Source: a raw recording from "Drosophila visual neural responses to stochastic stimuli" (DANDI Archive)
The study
The authors image neurons of the motion-detection circuit in the optic lobe of living fruit flies during visual stimulation. They alter ion channel expression in single cell types to ask how the timing of excitatory and inhibitory inputs bears on the speed tuning of the direction-selective T4 and T5 cells. Tm3 is one of the excitatory medulla inputs to T4.

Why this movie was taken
It is one of many recordings, collected to measure the responses of individual cell types in control and manipulated flies. This is a control female with no manipulation listed (Tm3_GC6f). Tm3 neurons carry GCaMP6f, which brightens as calcium rises. Single panel, two-photon fluorescence (930 nm excitation). The clip is an excerpt, raw frames 5373-6152 of 10105, with 4 averaged per frame: 195 frames, 0 to 59.69 s, about 0.31 s apart, assuming the stated 13 Hz rate (the series header says 3 Hz, taken to be an error). Averaging hides faster changes. Visual stimuli were used in the session, but what was shown during this clip, and when, is not stored. Stripes or uniform flicker are probably stray stimulus light. Frames appear already motion-corrected, so jumps or black margins may occur. Lightly smoothed, fixed contrast, enlarged 2x; scale and orientation unknown. No structures are labelled. The clip was not chosen for its content and may be uneventful.

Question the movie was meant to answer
How does calcium in unmanipulated Tm3 neurons change over time during a visual stimulation session, if at all, and where in the field?

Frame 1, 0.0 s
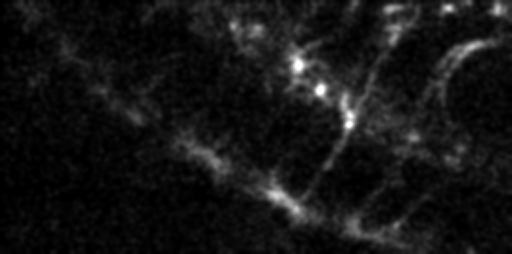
Tm3 neurons carry light-increment signals through the fly's medulla. From other work, their cell bodies lie at the medulla's outer surface, and each sends a neurite inward across the layers, with dendrites in M1 and M5, outputs in M9/10 and a terminal in the lobula. L1, a lamina neuron that depolarises to darkening, releases glutamate that inhibits Tm3, so brightening relieves that inhibition, although GABA and other cells also shape the response (PMC6845231). Tm3 then depolarises, calcium enters and acetylcholine release excites T4 dendrites in layer M10. The timing of this input relative to T4's other excitatory and inhibitory inputs helps set T4's speed tuning. This unmanipulated fly shows how Tm3 calcium normally behaves.

Here Tm3 processes form a long, patchy band along the edge of the labelled tissue. A thin neurite links it to a roughly parallel row of swellings, and two fainter neurites rise from the band farther along. In another Tm3 fly, cell bodies lie just outside a similar band, so the band is probably the outer dendritic layer (M1) and the row arbors near M5, but no landmark here proves this.

GCaMP6f is brightest in a few swellings along that row, moderate in the band and dim in the connecting neurites. That could reflect higher calcium, but also more indicator, thicker processes or better focus. One frame gives no baseline, so whether any Tm3 is responding remains open.

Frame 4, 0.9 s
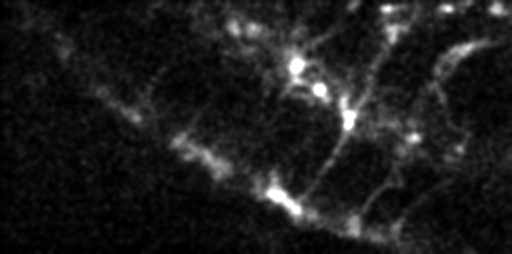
Tm3 calcium may be starting to rise in both layers at once, but the fly's brain also moved, so this is tentative. At 0.3 and 0.6 s the neurite above the brightest junction drops out and a different side branch appears. Processes cannot rearrange that fast, so the tissue must have moved through the focal plane.

By 0.9 s that neurite is back, making its plane close to the one at 0.0 s, and GCaMP6f is brighter than at the start in the row of swellings and in the band. Nearly all of the gain comes in the last 0.3 s, fast enough for calcium entering depolarised Tm3 cells. The unlabelled tissue stays dark, which argues against stray stimulus light.

A shared rise would fit brightening over many columns, relieving L1's inhibition together. However, the curved process and thin neurites look different from the start, so better focus could explain part of the gain. A rise that lasts, or decays smoothly with the same processes in focus, would favour calcium.

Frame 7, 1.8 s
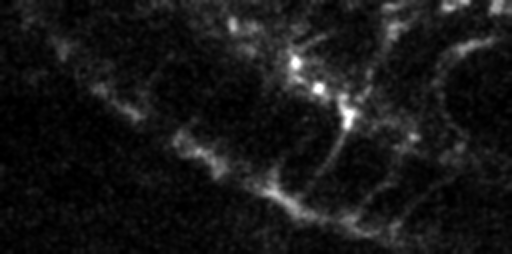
Tm3 calcium probably stayed high until about 1.2 s and then fell in both layers. GCaMP6f holds its level from 0.9 to 1.2 s in the swellings and in the band patch beside the connecting neurite, with most of the same processes in view, so the rise was not a single-frame flash. Both then dim by 1.5 s, and further by 1.8 s. A fall over about 0.6 s fits calcium being pumped out and buffered as depolarisation ends, with GCaMP6f's own slow unbinding stretching the decay.

Focus still muddies this. At 1.5 s another thin neurite appears beside the connecting one, and by 1.8 s the connecting neurite fades toward the band and its continuation above the junction breaks up, so the tissue shifted while dimming. The farther band patches lose about as much as the nearest one, roughly a third, so the fall is shared along the band and no response confined to certain Tm3 columns shows here. A repeat of the rise in the same places would favour calcium.

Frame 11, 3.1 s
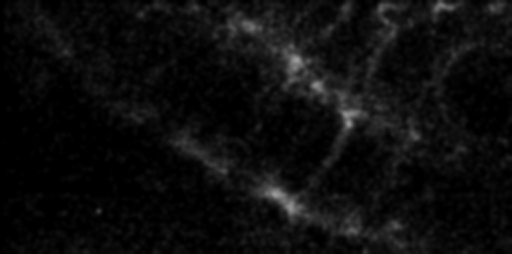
Tm3 calcium probably finished falling toward a lower level, with most of the drop over by 2.2 s. GCaMP6f dims sharply in the swellings between 1.8 and 2.2 s, while the side branch above the row stays in view, so focus loss alone is a weaker explanation for this step. The swellings then change little until 2.8 s. A quick fall followed by a plateau fits calcium clearance after Tm3 depolarisation ends, with the rate partly set by GCaMP6f's unbinding.

The farther band patches keep dimming with the nearer ones, so the fall still looks shared across columns. The band patch beside the connecting neurite recovers slightly by 2.8 s and holds up best, but one small local difference does not show a separate response.

The further dimming at 3.1 s is less trustworthy: the junction changes shape and the thin neurites farther along nearly vanish, so the tissue probably moved again. No second rise has appeared to confirm the first.

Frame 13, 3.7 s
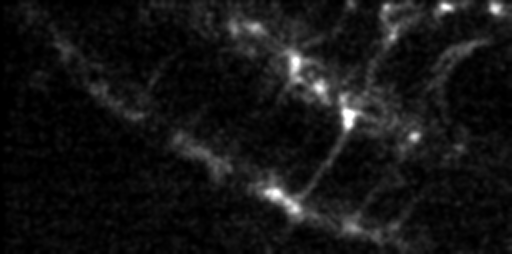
Tm3 calcium probably rises a second time, about 2.5 s after the first. GCaMP6f brightens strongly in the row of swellings by 3.4 s, and the junction and the small bouton-like spot beyond it brighten again by 3.7 s. The band patch beside the connecting neurite follows more modestly. The same places brightened before, the repeat that earlier notes said would favour calcium. Renewed depolarisation, perhaps as brightening lifts L1's inhibition, would open calcium channels in arbors of both layers within a few hundred milliseconds.

Focus must contribute, though. The tissue looked smeared at 3.1 s and is now crisp, the thin connecting neurite sharpens, and two neurites reappear above the farther band, as at the start. Yet the swellings are already bright at 3.4 s, when different side branches are in view, so a single favourable plane does not explain the gain well. Repeated brain movement could still mimic a recurring response, and no stimulus record can separate them.

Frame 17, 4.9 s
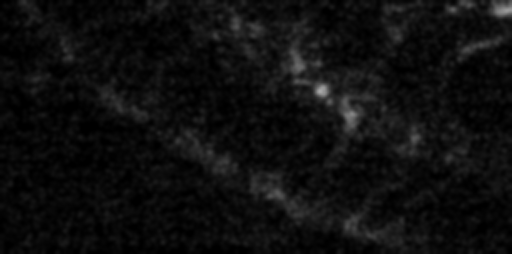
Tm3 calcium probably falls again in both layers, completing a second rise and fall much like the first. GCaMP6f dims steeply from 3.7 to 4.3 s in the junction, the other swellings and the band patch beside the connecting neurite, then changes little until 4.6 s. This drop of about 0.6 s followed by a plateau resembles the first decline and fits calcium clearance as depolarisation ends, with GCaMP6f unbinding slowing the visible decay.

Focus loss contributes, since the connecting neurite breaks up as early as 4.0 s. Yet at 4.6 s much of that neurite is traceable again while the junction and band stay far dimmer than at 3.7 s, which favours a real calcium fall, though the plane is not identical. By 4.9 s the tissue has probably moved: a swelling beside the junction looks rounder and the neurite fades, so the last dimming says little about calcium.

Two similar cycles could reflect a repeating stimulus, but two are too few to establish a rhythm, and recurrent brain movement remains possible.

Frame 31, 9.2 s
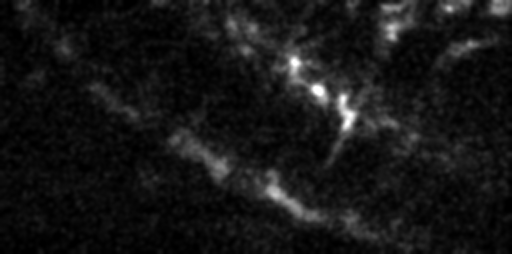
Tm3 calcium probably stays low for about four seconds, then rises a third time in both layers. In the row of swellings the rise is about as strong as the second but weaker than the first. GCaMP6f is at its dimmest from about 7 to 8.6 s, although blurred swellings and changing neurites mean tissue movement contributes to that low. Between 8.9 and 9.2 s the junction, its neighbouring swellings and the nearer band patches brighten sharply.

This is the best evidence for calcium so far: at 8.6 s the junction already has nearly the same forked shape and the bead beside it is visible, yet both are far dimmer. A sharper connecting neurite at 9.2 s shows that focus still adds to the gain. Renewed depolarisation, perhaps from brightening, would explain the speed. The band's far ends gain little, through either weaker local input or a tilted plane.

About 5.5 s separates this rise from the second, against 2.5 s before, so these rises do not support a fixed 2.5 s rhythm.

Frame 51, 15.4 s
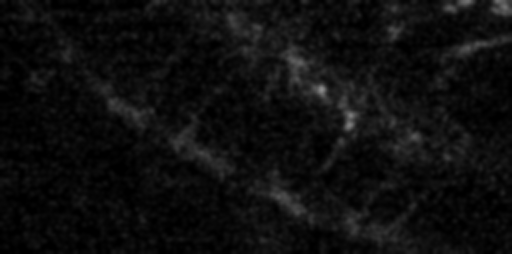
Tm3 calcium probably stays raised for about five seconds with several fluctuations, then declines in both layers. GCaMP6f peaks near 9.5, 11.1-11.4, 12.6-12.9 and 13.8 s. Between peaks it dips in the swellings and nearest band patch together, losing about a third by 12.0 s and again by 13.2-13.5 s. The 13.8 s peak is as strong as the earlier ones, so calcium entry had not yet ended. Several brief depolarisations would fit. However, the brightest frames at 9.5, 11.1 and 13.8 s share the forked view of the junction, so tissue movement probably exaggerates some swings. At 12.6 s the arbors are bright although the connecting neurite reaches the band, so that view does not by itself make them dim.

The main fall runs from 14.2 to 15.4 s, as depolarisation probably ends and calcium is cleared. Its last step is less trustworthy, because the connecting neurite breaks up and the curved process changes shape. The faint background outside labelled tissue fluctuates until about 13.5 s and then steadies. If that is stray stimulus light, a flickering stimulus may have stopped just before calcium fell.

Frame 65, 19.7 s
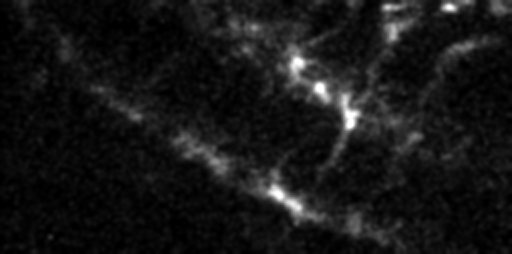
Tm3 calcium probably rests at a low level for about two to three seconds, then rises a fourth time in both layers, about as strongly as the third rise. GCaMP6f stays dim from 16.0 to 18.2 s while the plane varies, so the fall that the last note doubted at 15.4 s was probably partly real. The swellings and band then brighten sharply by 19.1 s. The best comparison is with 17.5 s, when the bead, the junction's upper prong and the connecting neurite were already recognisable but far dimmer, so calcium entry into depolarised Tm3 arbors explains the gain better than focus alone.

From 19.1 to 19.7 s the swellings and nearest band patch gain further, while the farther patches gain less. A neurite newly visible above the junction shows that the plane shifted, so this unevenness need not mean column-specific input. The rise comes about ten seconds after the third, which began the previous active spell, so a longer cycle may be present. Whether light drove it remains unknown.

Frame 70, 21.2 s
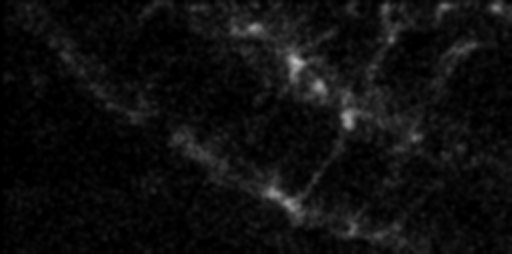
Tm3 calcium probably falls in both layers after the fourth rise, over about 1.5 s rather than the roughly 0.6 s of the first two declines. GCaMP6f dims in the swellings and nearest band patch by 20.0 s, but the band and the fainter arbors around the junction partly recover at 20.6 s before everything drops again by 21.2 s. The best comparison is 20.0 with 21.2 s: the connecting neurite reaches the band and the neurite above the junction is visible in both, yet the junction, the bead beside it and the band patch are far dimmer at the end. That favours calcium being cleared as depolarisation wanes over focus loss alone.

The brief recovery could mean that renewed calcium entry prolonged the response. However, the junction changes shape and the side branches differ at 20.6 and 20.9 s, so tissue movement may explain it, and it does not count as a fifth rise.

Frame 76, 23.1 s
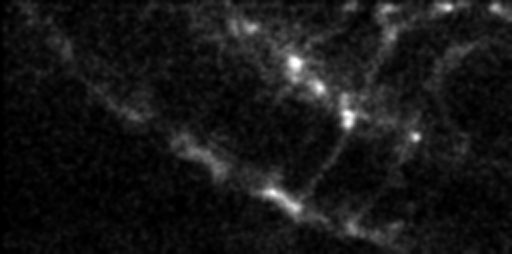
Tm3 calcium probably rises again within about 0.6 s of the last dip, falls, then rises once more, so the cells may be entering a series of short responses. GCaMP6f brightens in the junction, bead and nearest band patch from 21.2 to 21.8 s, stays fairly high at 22.2 s, and drops by 22.5 s before recovering by 23.1 s. Brief depolarisations with calcium cleared between them would fit, perhaps following repeated brightening.

Only the dips near 21.2 and 22.5 s are clear in both layers, and the slight dimming at 20.0 s is much shallower, so no fixed rhythm can be read from them. Each dip also shows the connecting neurite reaching the band, so brain movement could be returning the tissue to a dimmer plane. Against that, at 23.1 s this neurite and the one above the junction are both visible while the swellings are bright. The change at 22.8 s is less trustworthy, because the neurite breaks up and a new process appears.

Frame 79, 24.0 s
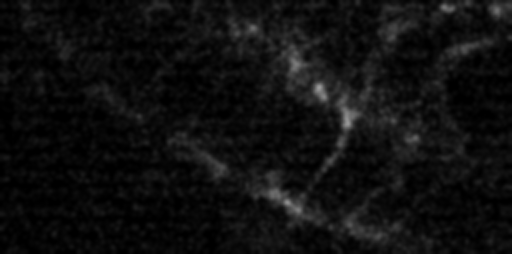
Tm3 calcium probably stays raised for about another 0.6 s and then falls abruptly in both layers. GCaMP6f remains strong in the junction and nearest band patch through 23.7 s, with modest dimming in some neighbouring swellings, then drops by about a third by 24.0 s. The connecting neurite stays about as bright as before while the junction, bead and band dim. That argues against a uniform loss of signal and favours calcium clearance from the arbors as depolarisation wanes. A third in 0.3 s is within reach of GCaMP6f, whose signal decays at about 1-5 per second at 20 °C (PMC5138832), although the junction's altered shape shows that the plane also shifted. Faint background stripes at 24.0 s may be stray stimulus light, but added light would not cause the dimming.

At 23.4 and 23.7 s the connecting neurite reaches the band while the arbors are bright, weakening my suggestion that this view marks a dimmer plane.

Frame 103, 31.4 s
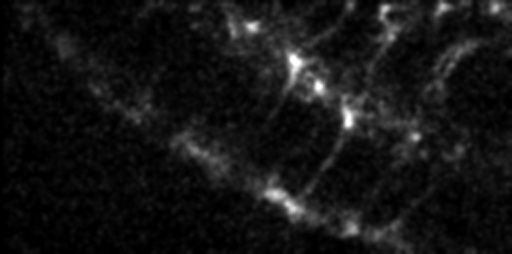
Tm3 calcium probably stays low until about 28.6 s, then rises strongly in both layers, perhaps as renewed brightening relieves L1's inhibition and depolarises many columns. GCaMP6f is only slightly higher by 28.9 s, climbs sharply to about 29.8 s, dips by 30.2 s and recovers by 30.8 s. By 31.4 s the junction, bead, neighbouring swelling and nearest band patch are again near their 29.8 s level or slightly above it.

The first climb, at 29.2 s, comes before the connecting neurite has sharpened, and the dip at 30.2 s coincides with altered side branches, so focus may contribute more to that dip than to the onset. At 31.4 s this neurite is no brighter than at 24.0 s although the junction and bead are far brighter, but one such pair is weak evidence for calcium entry mainly at the arbors. Averaged over active and quiet seconds so far, the neurite and the arbors both brighten nearly threefold, so calcium probably rises along the process too. The swelling beyond the bead now shows its own inward neurite, probably a Tm3 of another column.

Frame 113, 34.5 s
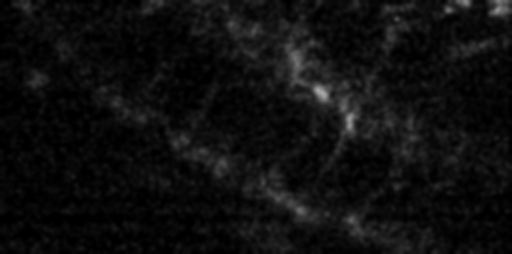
Tm3 calcium probably climbs further in both layers to about 32 s, dips, partly recovers and then falls. GCaMP6f peaks in the swellings and nearest band patch at 32.0-32.3 s, when the farther band patches also become brighter than at 31.4 s, through either a spreading response or a more favourable tilt. The band and the swelling beyond the bead have dimmed clearly by 32.9 s and both layers are weaker by 33.2 s. They recover part of the loss by 33.8 s, so renewed calcium entry probably prolongs the response, since one brief depolarisation should decay more smoothly.

By 34.5 s the junction, bead and band are far dimmer. The thin process linking the bead to the swelling beyond it is recognisable at both 33.8 and 34.5 s, which favours calcium clearance. However, the connecting neurite dims too and other neurites appear along the farther band, so tissue movement probably exaggerates this last drop. A second neurite beside the connecting one at 33.8 s probably belongs to another column's Tm3.

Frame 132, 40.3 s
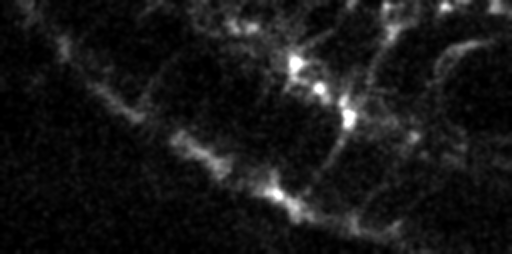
Tm3 calcium probably stays low for about four seconds, then rises strongly again in both layers. GCaMP6f dims further by 35.4 s and is dimmest near 38.5 s, then climbs steeply at 39.1-39.4 s along much of the band and the swellings. By 40.3 s the junction, bead and swelling beyond it gain most. The best comparison is 37.5 with 40.3 s: the same neurite curving away from the farther band is recognisable in both, yet the arbors are far dimmer at 37.5 s. That favours calcium entry, although the sharper connecting neurite shows that focus adds to the last gain.

The strong rises near 9, 19, 29 and 39 s are about ten seconds apart. Five to six seconds of fluctuating activity and four to five of quiet would fit repeated stimulus epochs that relieve L1's inhibition over many columns. The faint background outside labelled tissue supports this: it is steady from about 33.7 s and begins to fluctuate again near 39 s, and in each cycle so far it has fluctuated two to five times more during active spells than quiet ones. That is what stray light from a flickering stimulus would do, although what was shown is not stored.

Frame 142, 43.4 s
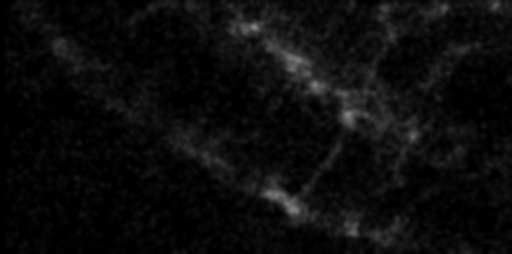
Tm3 calcium probably stays raised for about two and a half more seconds, with brief dips, then falls steeply in both layers. GCaMP6f remains strong in the junction, bead and swelling beyond it through 41.2 s, although part of the farther band is already dimmer, and both layers dip modestly at 41.5 s. By 42.2 s the junction and bead are fully bright again, so calcium entry probably continues. The nearest band patch is at its brightest of this spell at 42.8 s, but the junction widens and the row merges, so a shifted plane may explain this.

The collapse by 43.4 s is better evidence. The merged row and the junction's side branch still resemble 42.8 s, and the connecting neurite is clearer, yet the arbors are far dimmer. Calcium clearance as depolarisation ends fits this drop of about 0.6 s.

Earlier active spells fell near 4, 14-15, 24 and 34 s, so a fall near now fits the ten-second cycle. One dim frame cannot show whether the spell has ended.

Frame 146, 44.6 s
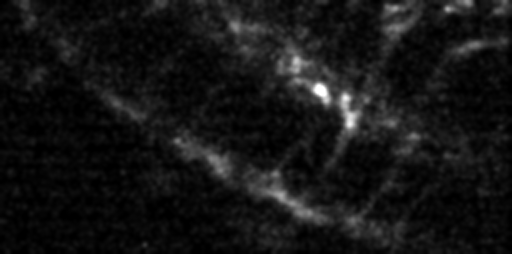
Tm3 calcium probably rises again in both layers only about a second after the last fall, unlike the quiet seconds that followed earlier falls. GCaMP6f stays low until 44.0 s, then jumps by 44.3 s in the bead, the junction and much of the band. By 44.6 s the bead gains further while the junction holds. Renewed depolarisation could open calcium channels this quickly. The faint background, darker at 43.4 s, has returned to its steady level by 44.0 s, so a last brightening may have driven this response, though that link is a guess.

Focus clearly adds to the gain: the junction's fork appears only at 44.3 s, and by 44.6 s the connecting neurite no longer reaches the band and another appears beside it. Yet the forked junction and bead were already recognisable at 8.6 and 17.5 s while far dimmer, so this view alone does not make them bright. The swelling beyond the bead gains less, through either weaker input or the shifted plane.

The dimming at 43.4 s may therefore have been a dip within a longer response.

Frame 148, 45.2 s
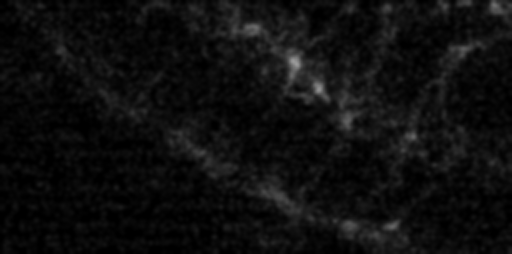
Tm3 calcium probably falls in both layers within about 0.6 s of its late peak, making this a short response of roughly a second. The first step is the better evidence: by 44.9 s the connecting neurite is sharper and can be followed at least as far toward the band, yet the bead, the junction's upper prong and the nearest band patch have all dimmed. Calcium clearance as depolarisation wanes would explain arbors losing signal while their neurite does not. The swelling beyond the bead becomes more compact and brighter, through either a later local response or a shifted plane.

The steeper drop by 45.2 s is less certain. The connecting neurite vanishes and the curved process shows much longer branches, so the tissue moved, probably exaggerating the loss. Dimming nevertheless reaches most of both layers, including the swelling beyond the bead, whose thin link to the bead is still recognisable, so some calcium decline is likely. Whether a quiet period follows will test the ten-second cycle.

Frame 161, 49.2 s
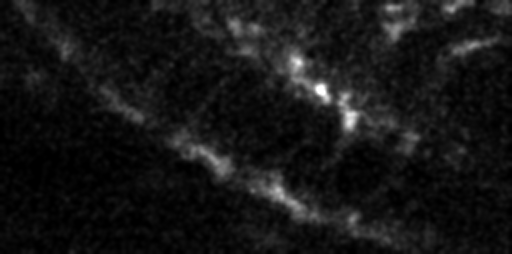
Tm3 calcium probably stays low for about three seconds, then rises abruptly in both layers, as the ten-second cycle predicted. GCaMP6f fades further through 47.4 s and is dimmest at 47.7-48.0 s, recovers from 48.6 s, then jumps by 49.2 s in the junction, bead, swelling beyond it and much of the band. A shared stimulus onset that lifts L1's inhibition over many columns could depolarise the arbors this quickly, and the background begins to fluctuate again near 48.9 s.

The low is best supported at 46.5 s, when the connecting neurite and another farther along can be traced yet the arbors are dim. At 48.0 s nearly every process fades, so tissue movement probably deepens that minimum. Focus also adds to the rise: the forked junction sharpens, and only a stub of the connecting neurite remains.

Strong rises near 9, 19, 29, 39 and now 49 s make repeated stimulus epochs more likely, with this spell's predecessor ending near 45 s. Averaged over the quiet seconds so far, the same swellings, band patches and neurite are in view as in active seconds, at about a third of the brightness. Brain movement therefore adds jitter but cannot explain the cycle itself.

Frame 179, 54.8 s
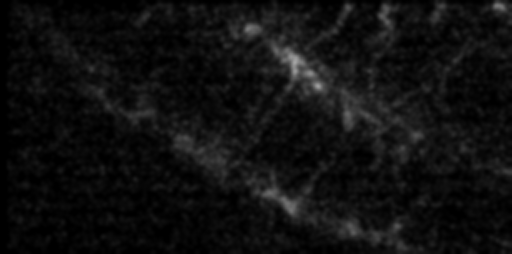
Tm3 calcium probably fluctuates within a five-second active period, then falls in both layers about when the ten-second cycle predicts. GCaMP6f drops in the bead and junction by 50.2 s, rebounds at once to its strongest at 50.5 s, dips again at 51.1 and 51.7 s, and then stays high from 52.0 to 53.5 s. The best comparison is 50.2 with 53.8 s: the connecting neurite reaches the band and the swelling beyond the bead shows its side branch and inward neurite in both, yet the bead and junction are clearly brighter later. That favours a real calcium dip and renewed entry, perhaps as L1's inhibition returns and lifts again. The blurred, merged row makes 51.1 s less trustworthy.

By 54.8 s both layers have dimmed steeply, but the junction loses its shape, the connecting neurite disappears and a dark margin reveals a large shift. Calcium clearance probably contributes, but movement exaggerates the loss. The dimming begins by 53.8-54.2 s, before the junction deforms, and the background's fluctuation also stops near 53.7 s, so the end of a flickering stimulus explains this offset better than brain motion alone. The dips have no regular spacing.

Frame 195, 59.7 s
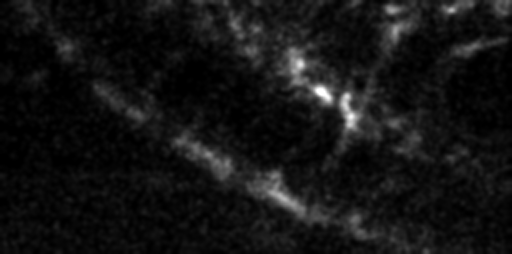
Tm3 calcium probably settles to a low level for about four seconds, then rises abruptly in both layers, again when the ten-second cycle predicts. GCaMP6f fades unevenly after 54.8 s and is dimmest near 57.8 s. It begins to climb at 59.1 s and by 59.4-59.7 s has surged in the junction, bead, swelling beyond it and much of the band. Renewed brightening that lifts L1's inhibition over many columns could open calcium channels this quickly.

At 58.2 s the bead and elongated junction are recognisable but far dimmer, and at 58.8 s the curved process is nearly as bright as at 59.7 s. Both comparisons favour calcium entering the arbors over a general gain in signal. Focus still adds, since the junction sharpens and a stub of the connecting neurite and the neurite above return.

Six strong rises near 9, 19, 29, 39, 49 and 59 s, each starting within about half a second of the background beginning to fluctuate, make repeated stimulus epochs the likeliest explanation. Because the stimulus is not stored, what light drove them remains unknown.

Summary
Tm3 neurons carry light-increment signals through the medulla. From other work, brightening relieves glutamatergic inhibition from L1, with GABA and other cells contributing (PMC6845231); Tm3 then depolarises, calcium enters and acetylcholine excites T4. Here Tm3 arbors in two layers, probably the dendritic layers M1 and M5, joined by thin neurites, brightened and dimmed together, so calcium probably rose and fell in both. Early on, GCaMP6f rose by 0.9 s and again by 3.4-3.7 s, then fell by 4.9 s. After a quiet spell, strong rises came near 9, 19, 29, 39, 49 and 59 s. Activity usually lasted five to six seconds, with shorter fluctuations, then subsided for four to five; the main falls came near 4-5, 14-15, 24, 34, 45 and 54 s. Repeated stimulus epochs are the likeliest cause. The faint background outside labelled tissue fluctuates about three times more during five-second windows that begin with each rise, and is steady otherwise, as stray light from a flickering stimulus would be. Three other control flies show the same ten-second period. The brain also moved through the focal plane, exaggerating several changes, notably at 4.9, 45.2 and 54.8 s.

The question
Yes, calcium in unmanipulated Tm3 neurons probably alternated between raised and low periods every ten seconds. Averaged over the clip, GCaMP6f is about three times brighter in active than quiet seconds in the junction, bead, neighbouring swelling and nearest band patch, and less than or about twice as bright toward the band's ends. The average quiet and active views show the same processes in the same plane, so focus cannot explain the cycle, although it affects single frames. The change is relative: the brightest swellings are clipped at the peaks, especially at 0.9-1.2 s, and calcium-independent fluorescence was not recorded. The stimulus is not stored, so its link to the response is inferred from timing.

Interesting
First, calcium stays raised for about five seconds although, in other work, Tm3 answers a single step of light only transiently (PMC6845231). Repeated increments within each epoch could sustain it. The fluctuations have no reliable rhythm and differ between epochs, as an irregular flicker might produce, but movement adds to them. Confidence is moderate; unaveraged frames aligned to the stimulus record would test it.

Second, the connecting neurite brightens about threefold with the arbors, so calcium probably rises along the process and not only where synapses lie. Out-of-focus light could contribute. Confidence is low to moderate; volumetric imaging with a calcium-insensitive red marker would test it.

Third, the response weakens from the middle of the band toward its ends, and this persists in the average over many planes, so a momentary tilt is not enough to explain it. Some Tm3 columns may see less of the stimulus, or the ends may include more unresponsive background. Confidence is low to moderate; mapping receptive fields with local flashes would distinguish these.

